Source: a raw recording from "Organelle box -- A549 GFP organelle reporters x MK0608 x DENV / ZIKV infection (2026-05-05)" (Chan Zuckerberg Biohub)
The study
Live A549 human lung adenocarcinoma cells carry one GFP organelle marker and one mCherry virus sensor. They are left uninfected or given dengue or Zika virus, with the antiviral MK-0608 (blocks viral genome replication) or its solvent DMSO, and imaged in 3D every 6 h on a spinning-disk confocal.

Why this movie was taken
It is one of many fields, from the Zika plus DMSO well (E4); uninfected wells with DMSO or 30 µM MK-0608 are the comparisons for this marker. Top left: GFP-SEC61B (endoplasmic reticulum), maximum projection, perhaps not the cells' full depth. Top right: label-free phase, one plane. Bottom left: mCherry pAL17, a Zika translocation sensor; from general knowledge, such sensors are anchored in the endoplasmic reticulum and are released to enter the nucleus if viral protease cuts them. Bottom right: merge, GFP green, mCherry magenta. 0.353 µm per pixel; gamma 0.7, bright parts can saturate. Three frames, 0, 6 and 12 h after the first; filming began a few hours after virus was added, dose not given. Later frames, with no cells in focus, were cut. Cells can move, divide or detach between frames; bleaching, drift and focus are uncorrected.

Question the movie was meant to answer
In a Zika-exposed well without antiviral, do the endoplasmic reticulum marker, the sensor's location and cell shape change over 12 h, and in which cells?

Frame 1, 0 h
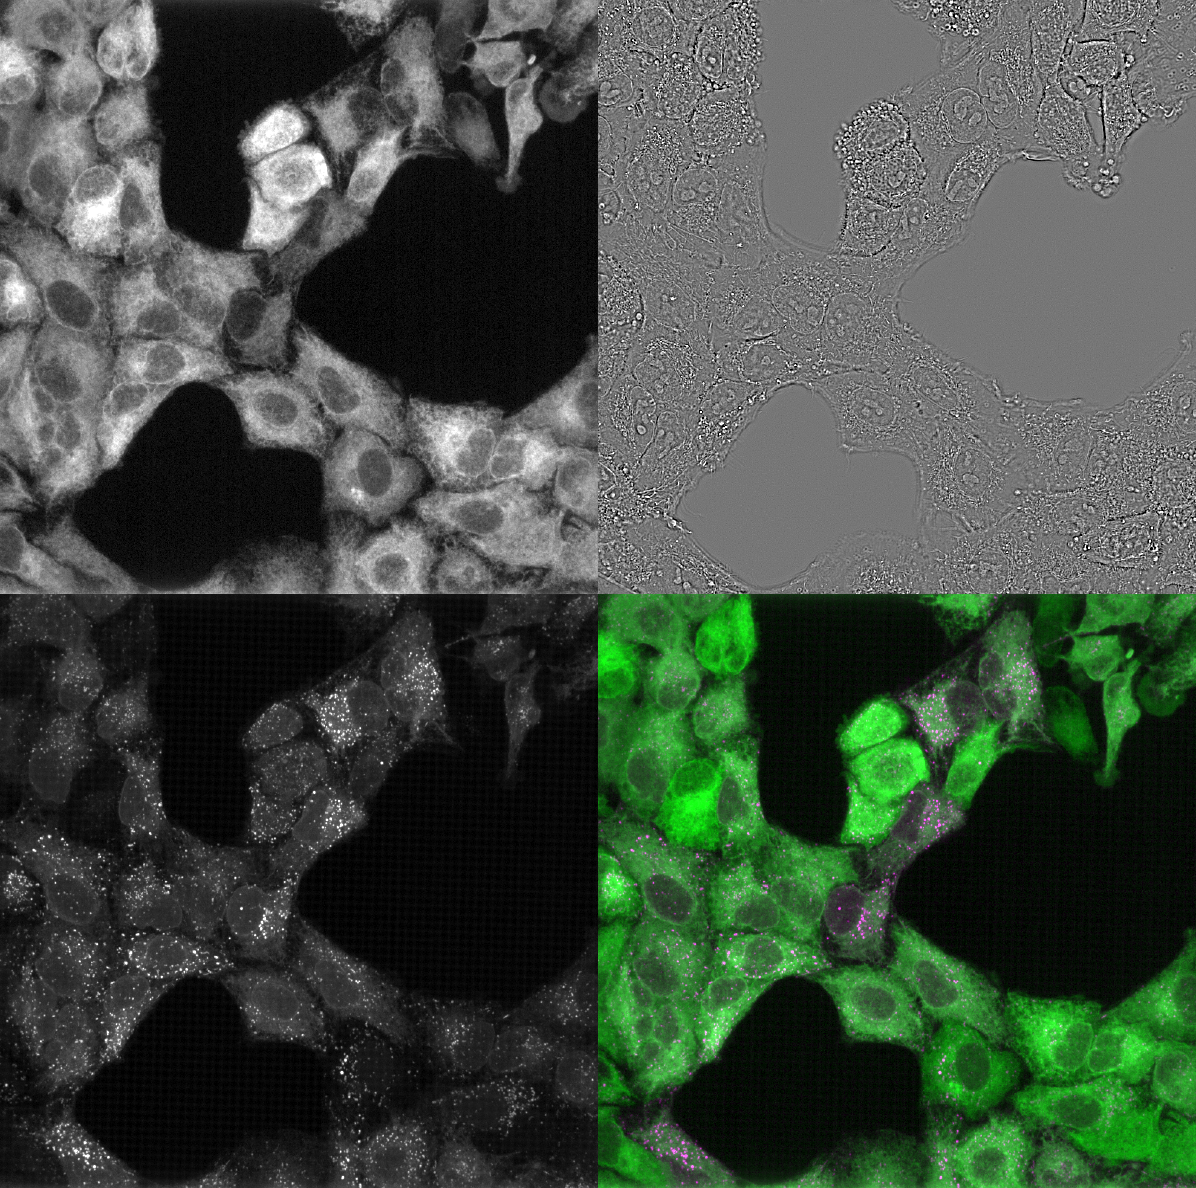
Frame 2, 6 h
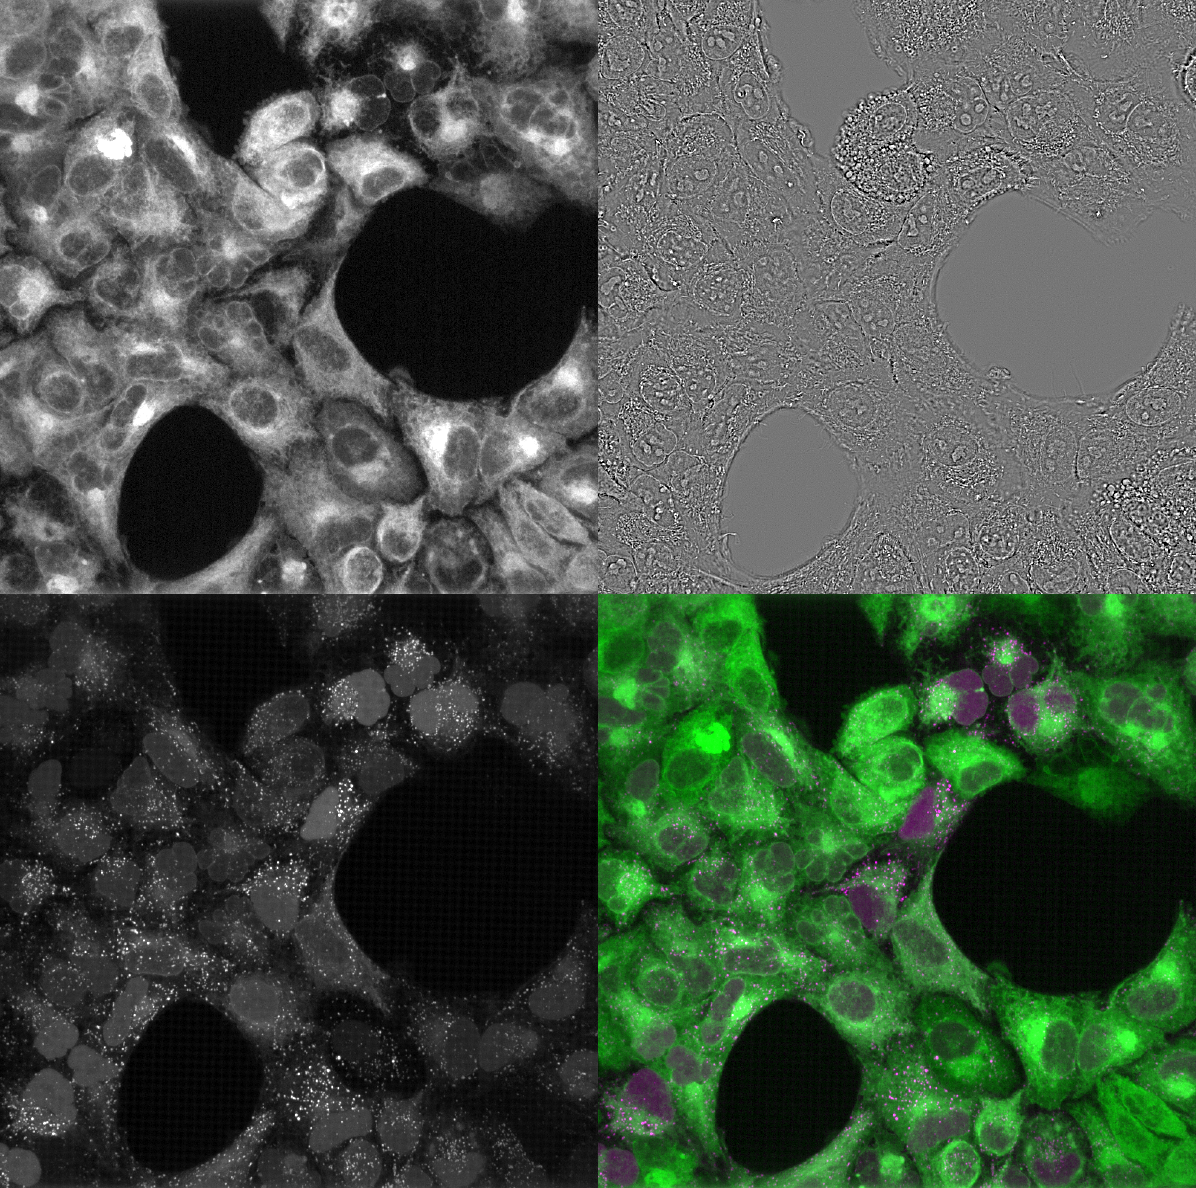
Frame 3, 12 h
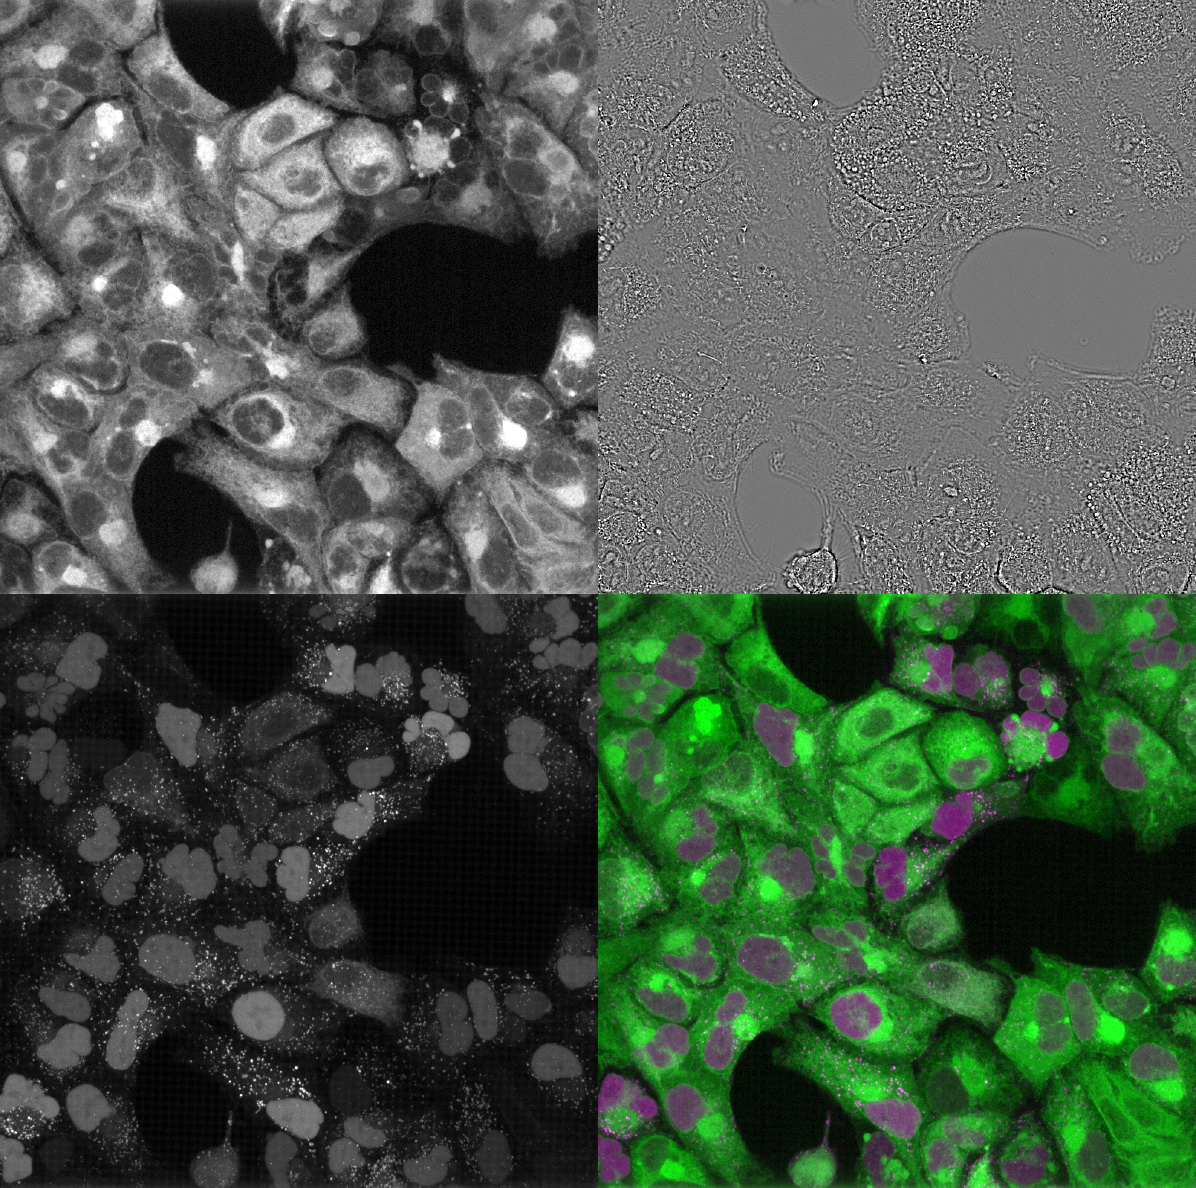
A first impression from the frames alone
Nuclei form petals of nearly round lobes around an ER hub, and one cell contracts with a beaded ER rim. Seen: at 6 h several round, sensor-filled lobes surround a small ER focus. At 12 h one rosette has several small separate-looking lobes around a tiny ER star, and an adjacent cell is a contracted ball of beaded ER with lobes pushed to its edge. The lobes look more separate than simple indentation by one mass would give. Inference: radial pulling or pushing by a centrosome-organised hub may pinch the nucleus into near-separate micronuclei; failed mitosis is the main alternative. Contraction may be an end stage. Identities across 6 h are uncertain.

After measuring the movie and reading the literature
Petal-shaped nuclei around a Zika-linked ER hub
In one Zika-exposed well, lung cells gather their endoplasmic reticulum into bright balls and some nuclei look like petals around them, but petal-shaped nuclei also occur in uninfected cells, so whether the virus makes nuclei more lobed is untested.

The key test did not happen: no blinded, per-nucleus comparison shows that infection makes nuclei more lobed, and the automatic shape measures I tried were too faulty to decide. What follows keeps that limit.

Two things are visible. First, the endoplasmic reticulum (ER) collects into compact bright hubs. From 6 h on, 8 of 8 frames from three Zika fields hold 6-17 hubs each; 9 of 9 frames from three uninfected fields hold none. All Zika fields come from one well. This fits the published Zika replication compartment, an ER mass beside the nucleus associated with the centrosome and a bean-shaped nucleus (PMC8699624), also placed at the microtubule-organising centre in A549 cells (PMC13288479).

Second, some nuclei are petals around such a hub. In the main movie one has three or four lobes facing an ER focus at 6 h; at 12 h a rosette of five or six lobes surrounds an ER star, beside a contracted ball of beaded ER with lobes at its edge. Lobes in each group share a sensor level, and the rosette is one connected mask, so separate micronuclei are not shown. Maximum projection and image reduction could create or hide lobe separation. By unblinded eye, late Zika fields hold about 6, 5 and 5 rosettes, uninfected ones about 0-2 milder ones each. Beaded balls were seen in two cells, in two of three Zika fields.

Several results speak against a viral cause of the petals. One uninfected, MK-0608-treated cell seems to go from nearly oval to about five petals and partly back over 18 h, with no division caught. Lobed nuclei also occur in an uninfected DMSO field. A petal nucleus in E4_12 was lobed at 0 h, before sensor release and without a bright hub. Solidity of rosettes did not fall steadily: 0.76 then 0.78 in the main movie; 0.80, 0.69, 0.75 in E4_12. Many hubs adjoin nuclei that are merely bean-shaped.

My preferred reading, at about even odds, is that A549 nuclei can already lobe around a perinuclear mass and that the Zika compartment exaggerates this. Vimentin around the nucleus causes lobulation, including in TGF-beta-treated A549 (PMC11647624), but neither vimentin, centrosome nor DNA is imaged, so the mechanism is untested. Failed mitosis remains possible with 6 h gaps, and the beaded ball may be a dying cell, which is inference.

No source paper exists. I found no description of petals around the Zika compartment; what could be new is only that multi-lobed form, a variant of a known deformation.

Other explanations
1. Pre-existing lobed A549 nuclei made conspicuous by released sensor and the new hub, no viral effect on shape: 0.3. For: lobed nuclei at 0 h and in uninfected wells; no fall in solidity. Against: rosettes looked commoner in late Zika fields, but that count was unblinded and without denominators.
2. Failed mitosis giving multi- or micronucleated cells: 0.15. For: 6 h gaps hide divisions; lobes have their own rims; the contracted cell gives three mask pieces. Against: uniform sensor level, connected mask of the small rosette, apparent reversal in one uninfected cell.
3. Apoptotic fragmentation: 0.05 for rosettes, plausible for the contracted beaded balls (2 cells). For: contraction and beading. Against for rosettes: smooth rims, sensor retained, not shrunken. No death marker is imaged.
4. Overlapping cells in the projection: low for the small rosette (one hub, uniform sensor), but not excluded without the stacks.

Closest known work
Nearest: PMC8699624 (opened, passages). Zika forms a compact ER compartment beside the nucleus (79% of infected cells at 24 h) and the nucleus is typically distorted to a concave bean; microtubules and centrosome associate with it. Same: ER hub with a deformed nucleus. Differs: one concavity, not petals, in the passages read. Left as possibly new: only the multi-lobed form, which also occurs uninfected here.
PMC13288479 (opened, passages): Zika and West Nile vesicles cluster at the MTOC in A549 within vimentin and microtubule cages. Same cell line; its text gave no match for deformed, crescent, lobed or irregular nuclei.
PMC11647624 (opened, passages): perinuclear vimentin causes crumpled or lobulated nuclei, and is needed for the TGF-beta effect in A549. No virus.
PMC13517270 (opened, passages): Zika NS3 alone builds an ER compartment; no lobing in passages read.
PMC9640912 (opened, passages): live dengue ER/protease reporter; no lobing in passages read.
PMC12968617 (opened, passages): dengue compacts vimentin near the nucleus in U2OS.
PMC5303270 (opened): Zika causes extra centriolar foci and spindle mispositioning (abstract); no match for multi-, micro- or lobed nuclei.
PMC7381349 (opened, passages): Zika organelle changes; no lobing in passages read.
PMC516025 (abstract only): cytoskeleton and lobulation in HL-60.

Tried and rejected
Sensor-channel nuclear solidity: similar in Zika and uninfected fields; masks corrupted by puncta and weak nuclear contrast in controls, so it tests nothing.
Dark ER-hole counts: no separation; also caught cell gaps and missed or broke visible nuclei, so its null is not counted.
Lobe segmentation merged neighbours and puncta; redone without textured areas, still under-splits and clips edges, so the solidity and area values are rough.
Earlier wording that necks narrowed progressively is withdrawn: solidity did not support it.
Blinding was not done: the hub reveals the condition. E3_14, E3_0, E2_1 and E4_5 were not opened (limit of five).

Could the display make it? Maximum projection can flatten connected lobes into apparent petals, hide bridges, or stack a mass above the nucleus so that it looks like a hub; reduction in size hides thin bridges; gamma 0.7 was inverted before measuring, and hub peaks (0.84, 0.90) were not saturated. All movies had the same processing and fixed contrast, so projection alone does not explain hubs in 8 of 8 against 0 of 9 frames; it could explain apparent lobe separation. Frame selection: the main movie lost later frames to focus.

